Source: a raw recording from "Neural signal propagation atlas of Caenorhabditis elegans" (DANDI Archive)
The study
The authors activate single head neurons of C. elegans one at a time with a cell-sized two-photon spot, usually about every 30 s, while imaging calcium across the head, to ask how activity passes from each neuron to the others and how this compares with the anatomical wiring.

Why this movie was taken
It is one of many recordings made to build the atlas; nobody chose it for what it shows, and it may be uneventful. Worm 33 is an immobilized, awake young adult, strain AML462 (wild-type background), with nuclear GCaMP6s and the light-activated actuator GUR-3/PRDX-2 throughout its neurons. Stimulus times and targets are unavailable. Left: fluorescence (small spots are neuronal nuclei, brighter = more calcium; much larger blobs are probably not neurons). Right: dF/F against the first 7 s, orange up, blue down, saturating at ±100%, each frame averaged with the one before. Each frame is a maximum projection of about 25 planes, so depth is lost; 2 volumes/s, 0 to 59.01 s, an excerpt of a longer session. No motion or bleaching correction: movement gives paired orange and blue edges, and a flash only during a pulse can be laser artefact. Scale not recorded; the view may be rotated or mirrored.

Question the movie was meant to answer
Does calcium change in any head neurons during this minute, and if so where, when and in which direction?

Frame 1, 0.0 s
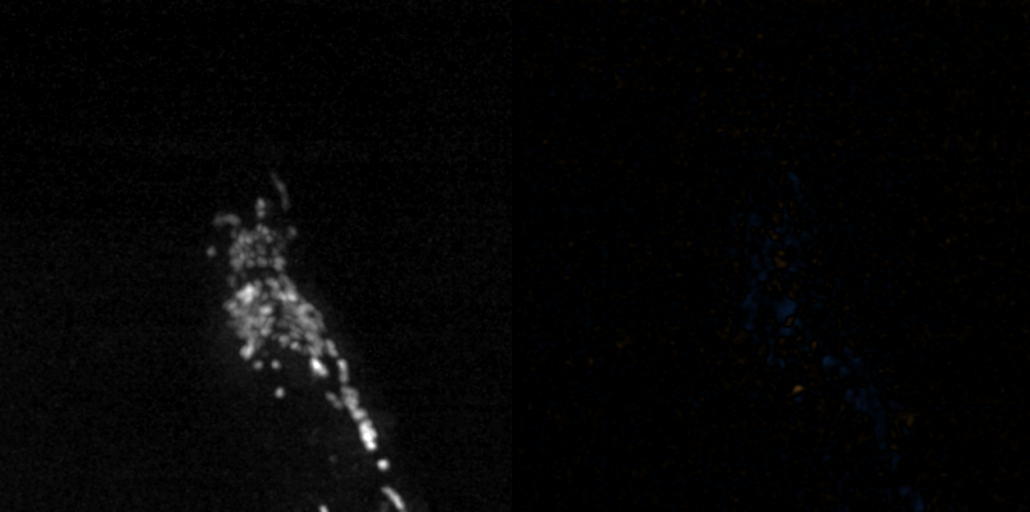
This is the head nervous system of an awake, immobilized worm, seen as neuronal nuclei carrying GCaMP6s. The nose is probably toward the sparse front end. Behind it sit the anterior ganglion and then the crowded ganglia around the nerve ring, whose neurites stay dark because the sensor is nuclear. The single file of bright nuclei trailing backward is probably the retrovesicular ganglion and front of the ventral nerve cord, which would make that side ventral.

Most C. elegans neurons signal with graded potentials. Depolarization opens voltage-gated calcium channels, and calcium spreads into the nucleus, so this signal is a slightly delayed, smoothed report of activity. Light on GUR-3/PRDX-2 should depolarize a chosen neuron, and the experiment asks which others follow through chemical synapses, gap junctions or released neuropeptides.

For now the network is near its baseline: nuclei differ in brightness, which mixes resting calcium with sensor expression, but none departs strongly from its own early average. The faint, shared dip across the ganglia and cord is too diffuse to name as inhibition; it may be slight movement or slow drift. The isolated nucleus behind the ganglia pairs a rise with a fall along its edge, which suggests displacement more than calcium entry.

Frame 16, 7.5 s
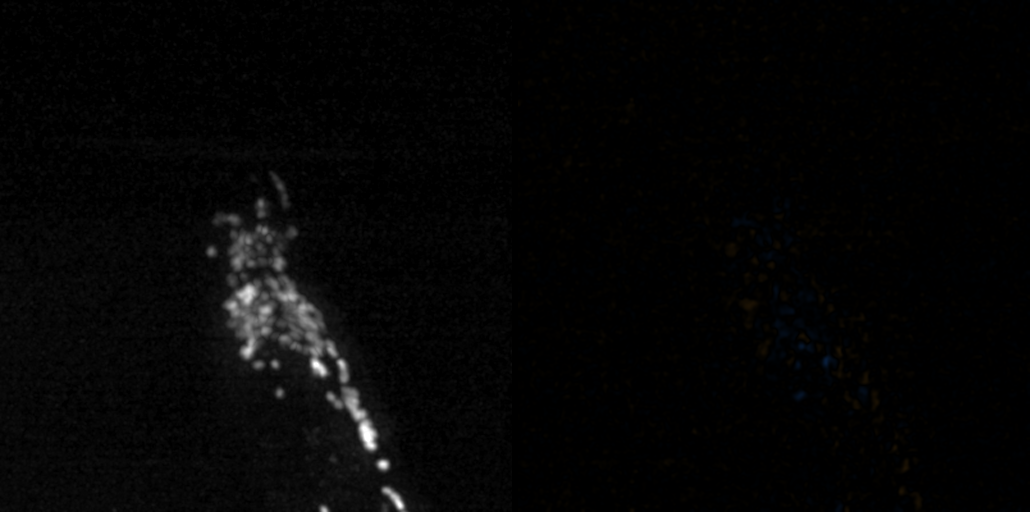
The network stays near its baseline, and no neuron shows a calcium change that lasts. The strongest signal is brief: around 5 s, one of the paired bright nuclei where the ganglia meet the cord rises sharply on one side while its other side falls. The pair shifts slightly, then returns by 6 s. Nuclear GCaMP6s usually decays over seconds, so a mechanical twitch explains this better than depolarization. A pharyngeal pump could tug these neighbouring nuclei, but that is a guess, and a brief contribution from a stimulus pulse cannot be excluded.

Across the ganglia, many nuclei brighten together at 1 and 4 s and dim at 6 s. One nucleus in the central ganglia follows this flicker clearly. Such quick, shared reversals probably reflect small movements in depth rather than the network switching between excitation and inhibition. The isolated nucleus behind the ganglia is now modestly dimmer than at the start, but a slight displacement would also do this, so it does not yet show falling calcium.

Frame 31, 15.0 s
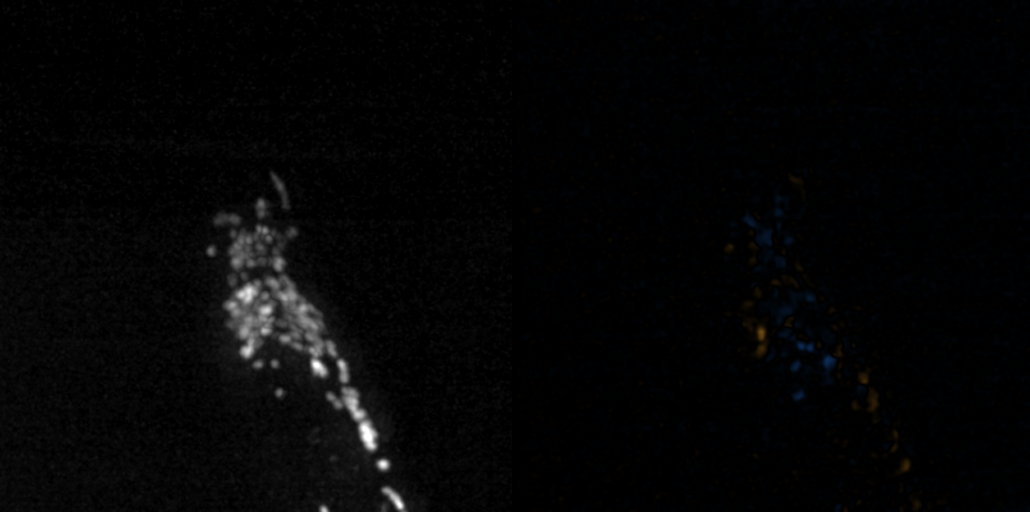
The network still shows no clear activation, but a few neurons now hold a lasting dimming. The isolated nucleus behind the ganglia has lost about a quarter to a third of its early signal, and several nuclei at the rear of the ganglia, toward the cord, stay below their early level in nearly every frame from 7.5 to 15 s. A similarly isolated nucleus beside the anterior ganglion stays level, as does the cord, so general bleaching does not explain this. Their calcium may be falling slowly, as when a graded neuron relaxes or loses excitatory drive, though a slow settling of the tissue remains possible.

The one persistent new rise appears in a small cluster at the rear edge of the ganglia, on the side away from the cord, faint from about 13 s and stronger at 15 s. Calcium entry could begin this way. However, nuclei along the cord brighten at the same moment while much of the anterior ganglion dims, so a slight roll or shift of the head is at least as likely. Only persistence after the cord settles would favour depolarization.

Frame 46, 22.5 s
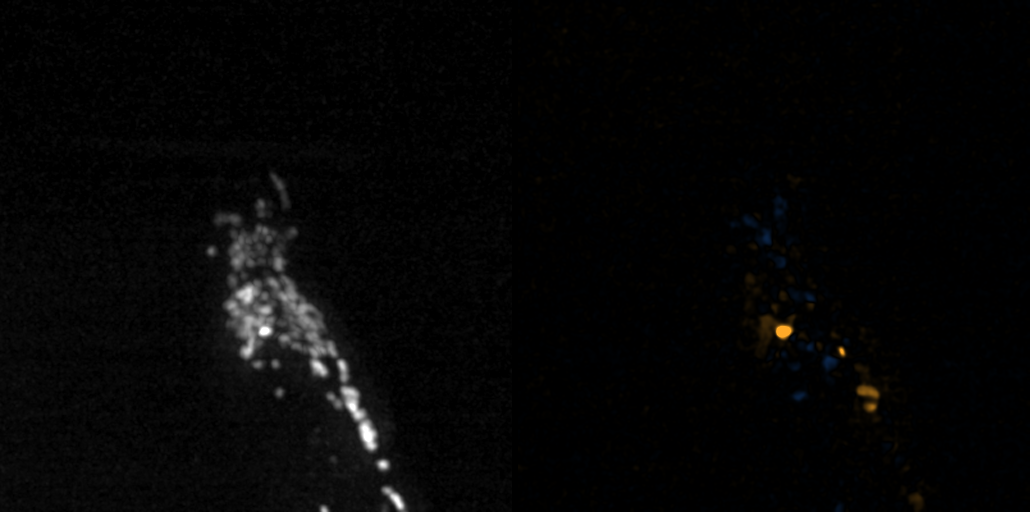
One neuron in the rear ganglia, on the side away from the cord, has now clearly activated. Its nucleus starts to brighten faintly at 17.5 s, is distinct by 19 s and saturates the dF/F scale by about 20-21 s. It is still bright at 22.5 s, with no matching loss along one edge, so movement or a laser flash fits poorly. Sustained depolarization is probably driving calcium entry faster than pumps can clear it. Whether the trigger was direct GUR-3 stimulation, input from another neuron or spontaneous activity cannot be told.

The cluster beside it stayed raised as the cord faded at 16-17.5 s, which slightly favours a real rise, but its later diffuse glow may be partly light spreading from this neighbour. A twitch at 20 s gives paired edges near the cord junction. By 22.5 s, two nuclei at the front of the cord and a small spot near the junction brighten without such clear pairing, possibly recruited later, though this needs to persist. The isolated nucleus stays dim.

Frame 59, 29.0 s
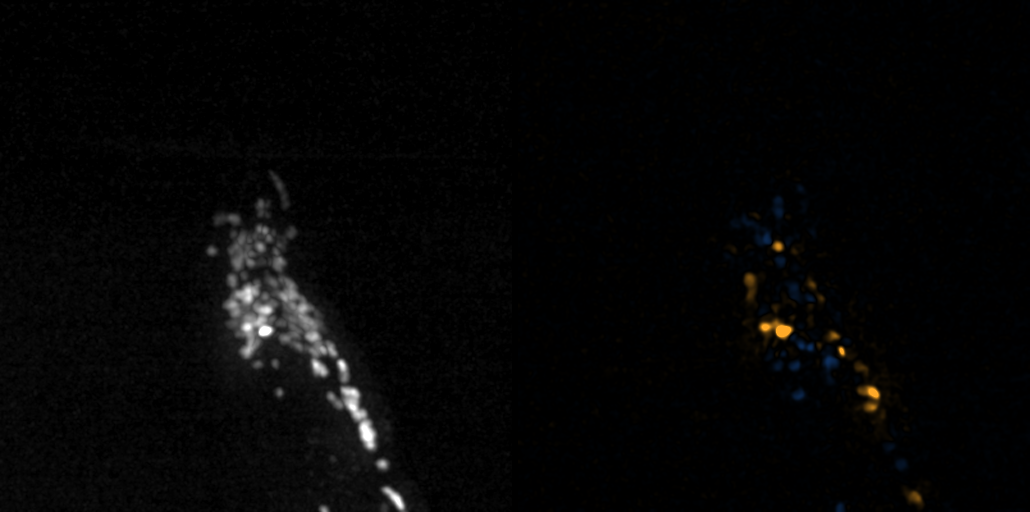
The activated neuron in the rear ganglia holds its calcium high, and a wider set of neurons now joins it. Its nucleus stays saturated from 22.5 to 29 s, far too long for a laser pulse, so depolarization is probably being maintained, although clipping hides whether calcium is still climbing. Beside it, what was diffuse glow becomes a distinct nucleus from about 26 s and is strong by 29 s, which favours that neighbour's own calcium entry over spread light. A small nucleus in the anterior ganglion begins a slow rise at about 25-26 s and has roughly doubled by 29 s.

The spot near the cord junction peaks around 23-26 s at more than three times its early level and is already falling by 29 s, a rise and decay that look like a calcium transient. A nucleus just forward of it follows the same course. The front-of-cord nuclei, which began to rise within about a second of the spot, stay raised while their positions hold, so real recruitment is likely and a shared input is possible.

Meanwhile, the isolated nucleus and several rear-ganglion nuclei remain dim. In the anterior ganglion, one nucleus close to the rising one has lost about half its early signal without moving, so its calcium is probably falling. Opposite, lasting changes could reflect a network state favouring some neurons while suppressing others, as seen in other immobilized worms; these staggered onsets alone cannot show that the first neuron drives the rest.

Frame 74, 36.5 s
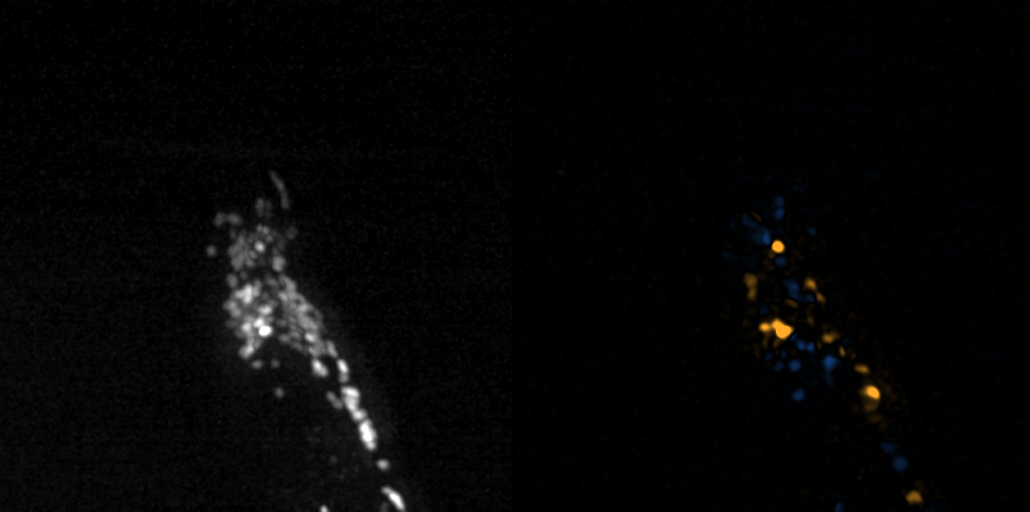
Activity is now moving in different directions in different neurons instead of rising together. The small neuron in the anterior ganglion keeps gaining calcium: its nucleus reaches the top of the dF/F scale by about 32 s and its raw signal is more than three times its early level by 36.5 s, so it is probably still depolarized. The nucleus just beside it keeps dimming, in the opposite direction.

The first neuron to activate in the rear ganglia stays clipped in both displays, so any change in its calcium is hidden; averaged over neighbouring sweeps its raw nucleus is about as bright as at 29 s. A lobe on its side toward the anterior ganglion is a separate nucleus, divided from it by a dimmer gap, and it too holds a raised signal. Its neighbour on the outer side stays strong until about 35 s and then weakens, as expected if entry slows and pumps clear calcium.

The spot near the cord junction has fallen to about half its peak rise by 30 s and to about a quarter by 35 s, completing a transient of roughly 10 s. At the front of the cord, one nucleus holds while its partner fades, and a nucleus farther back drops by about a third without shifting. The isolated nucleus and rear-ganglion group stay low, so the decreases also persist.

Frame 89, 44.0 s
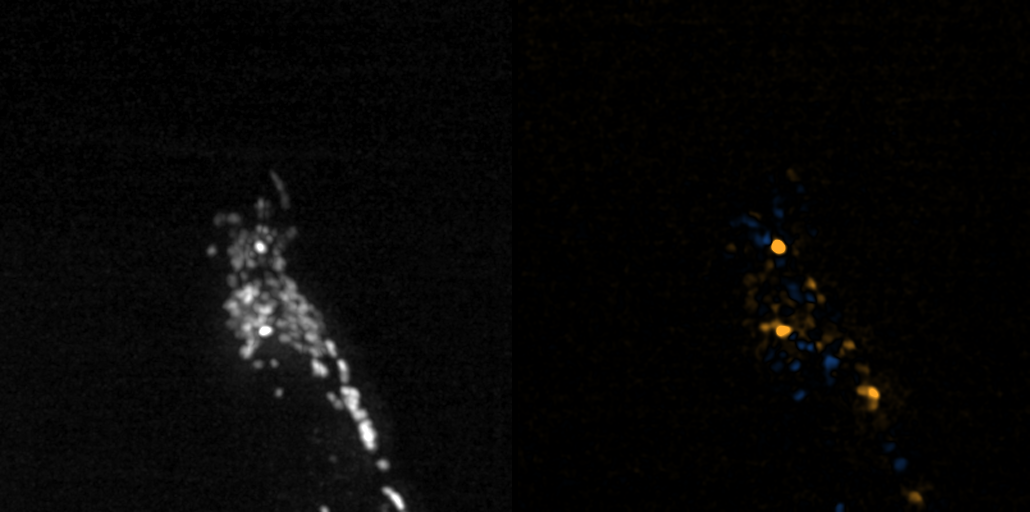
The active set changes membership: two neurons keep their calcium high while weaker responses subside and another neuron starts to rise near the cord. The small anterior-ganglion neuron is still gaining calcium. Its dF/F stays clipped, but its raw signal climbs from about three and a half times its early level at 36.5 s to about five times by 44 s when neighbouring sweeps are averaged, well beyond the frame-to-frame flicker. The first active neuron in the rear ganglia also remains clipped, more than 20 s after reaching the ceiling, which suggests a maintained depolarized state or slow calcium clearance.

A nucleus at the junction with the cord, lying just behind the spot that faded earlier, begins to brighten at about 40 s and nearly doubles by 44 s. It is a separate nucleus that stayed at baseline while the first spot flashed, so a second junction neuron is probably taking in calcium.

The rear-ganglion neighbour on the outer side keeps weakening, as does a patch at the outer edge of the ganglia, consistent with calcium being cleared after weak activation. The nucleus beside the first neuron, toward the anterior ganglion, flickers but stays raised. At the front of the cord, the signal switches between one lobe and two from sweep to sweep while its total barely changes, so a real rise is probably being sampled at slightly different depths. The isolated nucleus and rear-ganglion group remain low.

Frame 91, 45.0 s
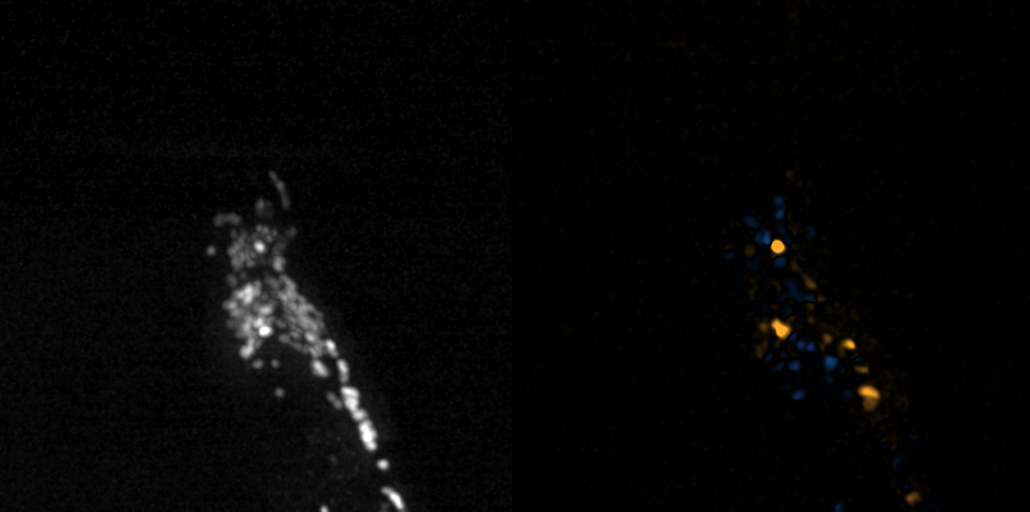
No new neuron is recruited in this second, but one already rising keeps going: the junction nucleus that began to brighten near 40 s reaches more than twice its early level by 45 s. The nucleus stays in place, and its change continues the earlier climb, so calcium entry explains it better than a shift.

Many anterior-ganglion nuclei dim together by 45 s, but only by several per cent, and they recover half a second later with no measurable displacement of the ganglion. This is sweep-to-sweep flicker and does not show inhibition spreading through the network.

The small anterior-ganglion neuron remains clipped in dF/F. Its raw nucleus is dimmer at 44.5 and 45 s than at 44 s, which belongs to the same flicker; its average still lies on the slow upward course. The first rear-ganglion neuron stays high, and the nucleus beside it toward the anterior ganglion is still present at 45 s, blurred into it at 44 s and distinct again now. The isolated nucleus and rear-ganglion group remain low.

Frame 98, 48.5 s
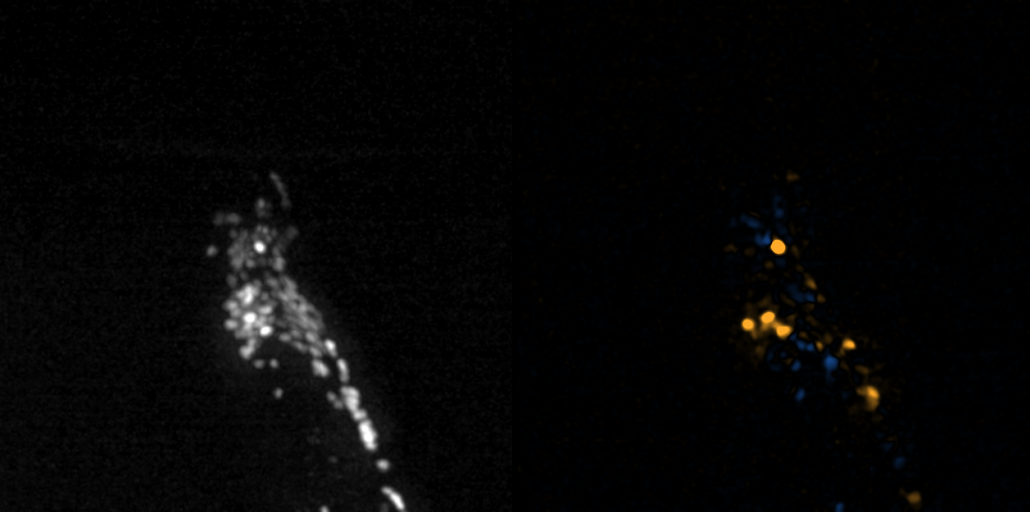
Two more neurons in the rear ganglia now take up calcium, beside the one that has been active since about 19 s and on its outer side. A diffuse glow strengthens there from 46.5 s. The nearer nucleus becomes distinct by about 47.5 s and the outer one at 48 s, and both reach about the top of the dF/F scale by 48.5 s. The nearer one is also much brighter in the raw signal, without a matching loss beside it, so depolarization fits better than movement. Their half-second offset is too short to show that one drives the other; they may share an input. This rise begins about 30 s after the first neuron's, matching the usual stimulus spacing, but a pulse remains a guess.

The junction nucleus that has been rising since about 40 s holds at more than twice its early level, as expected of real calcium entry. The small anterior-ganglion neuron and first rear-ganglion neuron stay high, and the isolated nucleus stays low, so the new activation adds to the existing pattern.

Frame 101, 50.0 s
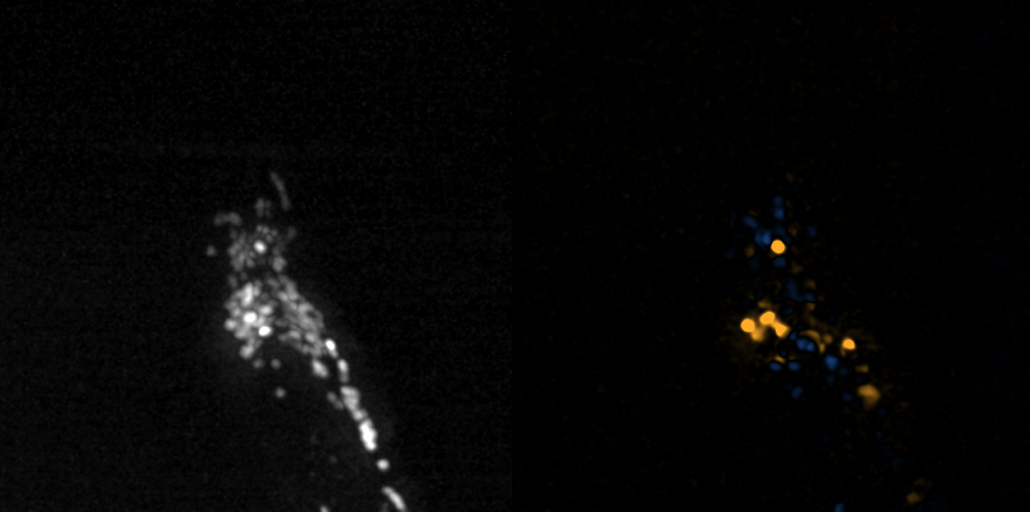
The two newly active neurons in the rear ganglia keep their calcium high, so the rise is probably genuine depolarization and not a brief stimulus flash or a twitch. Both stay at the dF/F ceiling from 48.5 to 50 s. The outer neuron's raw signal is still growing through this interval, from roughly three to more than four times its early level, so calcium entry is still outpacing clearance although the dF/F display no longer shows it. The nearer one is clipped even in the raw display, which hides its course. The glow between them strengthens into a distinct lobe by 49.5 s; this could be another neuron joining or light from two bright neighbours overlapping.

The junction nucleus also strengthens slightly by 50 s, further supporting real calcium entry there, while the front-of-cord signal weakens. A brief twitch at 49.5 s gives paired edges just behind the active cluster, where small nuclei jump and return. The isolated nucleus has moved slightly and its dimming is weaker, so this does not show calcium recovery. The first rear-ganglion neuron and the small anterior neuron remain high.

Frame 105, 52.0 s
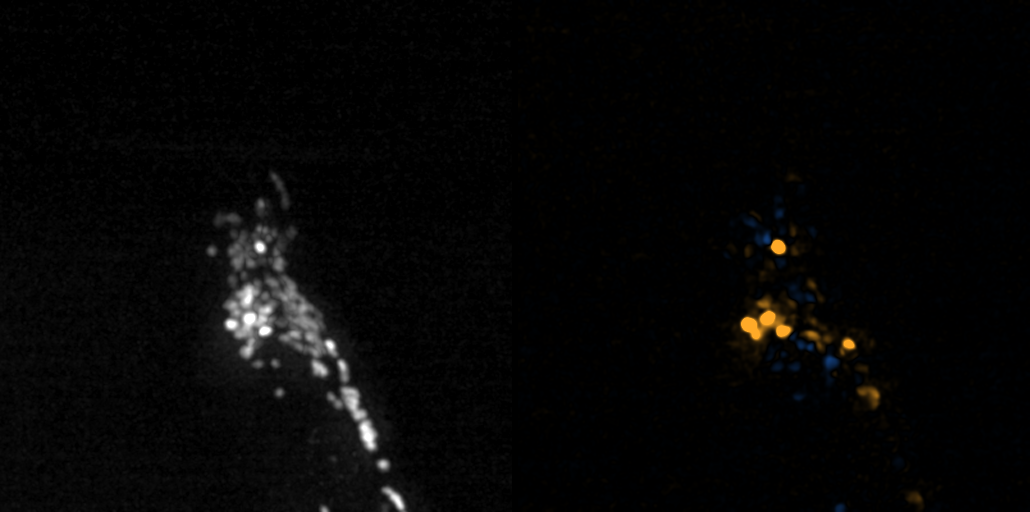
The newest active neurons in the rear ganglia are still gaining calcium, so the response that began near 47 s has not clearly peaked. dF/F is clipped, but the outer neuron's raw nucleus brightens from moderate at 50 s to one of the brightest in the ganglia by 52 s, more than five times its early level. Depolarization is therefore probably still holding calcium channels open.

The lobe between the two new neurons also reaches the ceiling by about 51 s and sharpens into a compact spot. This favours a third neuron joining over overlapping light, whereas the wider haze around the group is probably their spread fluorescence. A small nucleus just forward of the group rises modestly, but it could be lit by its neighbours.

The active nuclei keep growing after the twitch at 49.5 s has passed, so movement explains little of it. Arc-shaped rises toward the cord appeared with that twitch and persist, so they may be tissue that settled slightly out of place. The front-of-cord signal is weaker than before but still above its early level. The junction nucleus, the small anterior neuron and the first rear-ganglion neuron stay high.

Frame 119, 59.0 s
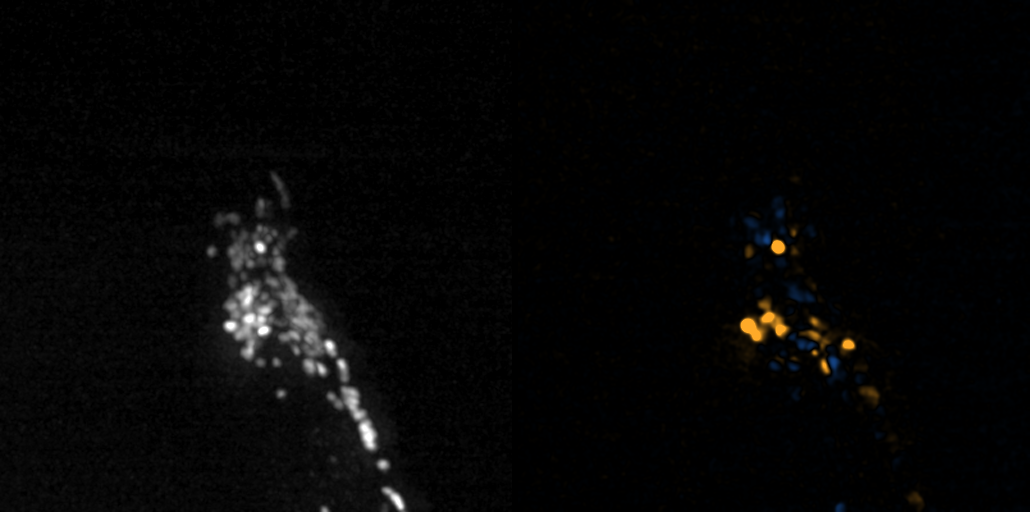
The rear-ganglion response has passed its peak in some neurons, so calcium clearance is probably overtaking entry. Of the two newer main neurons, the inner one is largest near 52-53 s, then its bright area shrinks by about half by 59 s, most of it after 55 s, while the haze around the group begins to recede. The first neuron, nearest the cord, shrinks much less, and the outer neuron stays near its plateau, so its depolarization probably lasts longer. The third neuron, between the inner and outer ones, keeps most of its rise. The small nucleus just forward of the group stays raised as the inner neuron falls, favouring its own calcium entry over borrowed light.

The small anterior neuron and the junction nucleus remain high, and the front-of-cord signal fades to about half its earlier rise. In the anterior ganglion, the nucleus beside the active one is now about 70% below its early level without having moved, the clearest lasting decrease. At 59 s, abrupt paired edges behind the junction and a slight shift of the isolated nucleus point to a twitch; several rear nuclei remain dim. The minute therefore shows staggered, sustained activation of a few neurons and a slow fall in at least one, but it does not establish what triggered them or which drives which.

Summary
C. elegans neurons mostly signal with graded potentials. Depolarization opens calcium channels, and nuclear GCaMP6s reports the resulting calcium with a delay. This head stayed near baseline until about 17 s, apart from brief twitches, a faint rise in a small rear cluster from 13 s and slow dimming in a few nuclei. One rear-ganglion neuron then activated, reaching the dF/F ceiling by 20-21 s and staying high to the end. At about 22 s a nucleus near the cord junction and the nuclei at the front of the cord rose almost together; the junction spot decayed over roughly 10 s, while the cord front faded slowly. A small anterior-ganglion neuron climbed from about 26 s, reached the ceiling by 32 s and kept gaining until about 46-48 s. A second junction neuron rose from about 40 s and held. From about 47 s, two neurons beside the first gained calcium within half a second of each other, and probably a third joined by 51 s. By 59 s the inner of the two had weakened while the outer stayed high. Meanwhile, one anterior-ganglion nucleus lost about 70% of its signal over the minute. Activity thus built up in steps, in a few neurons, while most changed little.

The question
Calcium does change, and the movie answers this partly. Increases are clear in the first rear-ganglion neuron (from 17.5 s), the small anterior neuron (from 26 s), the second junction neuron (from 40 s) and two further rear-ganglion neurons (from about 47 s). These are compact, last many seconds and also brighten in the raw signal, so neither twitch nor laser flash explains them. The first junction spot and the front of the cord are probably real too: they rise together at 22 s with little displacement, and the cord's total signal stays raised while its shape flickers. The decrease in the anterior nucleus is likely real, since it holds its place and fades steadily while the typical nucleus keeps its brightness. Decreases in the isolated nucleus and rear nuclei are less certain, because several change when the tissue twitches; general bleaching is unlikely. The frames cannot give cell identities, triggers, true peaks or who drives whom.

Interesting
First, two neurons held high calcium for at least 25 s. This could reflect a plateau potential, as reported in RMD neurons [PMC7704255], persistent input or slow clearance; I am confident of the duration, not the cause. Voltage imaging, or silencing the cell mid-plateau, would separate these.

Second, the neighbouring rear-ganglion neurons rose nearly together at 47-48 s, but ended differently: the outer one stayed high as the inner one weakened. They may share an input but differ in calcium handling. The near-synchrony is fairly sure and a shared input is a guess. Identifying the cells by multicolour labelling, then stimulating each in wild type and in unc-31 or gap-junction mutants, would test it.

Third, two neighbouring junction neurons behaved differently: one flashed at 22 s and decayed, while the other stayed flat until about 40 s and then held high. Both nuclei are visible side by side, so I am fairly confident they are separate cells. The first rose with the front of the cord and may share its input; that is a guess. Repeating the recording with known stimulus times would test it.

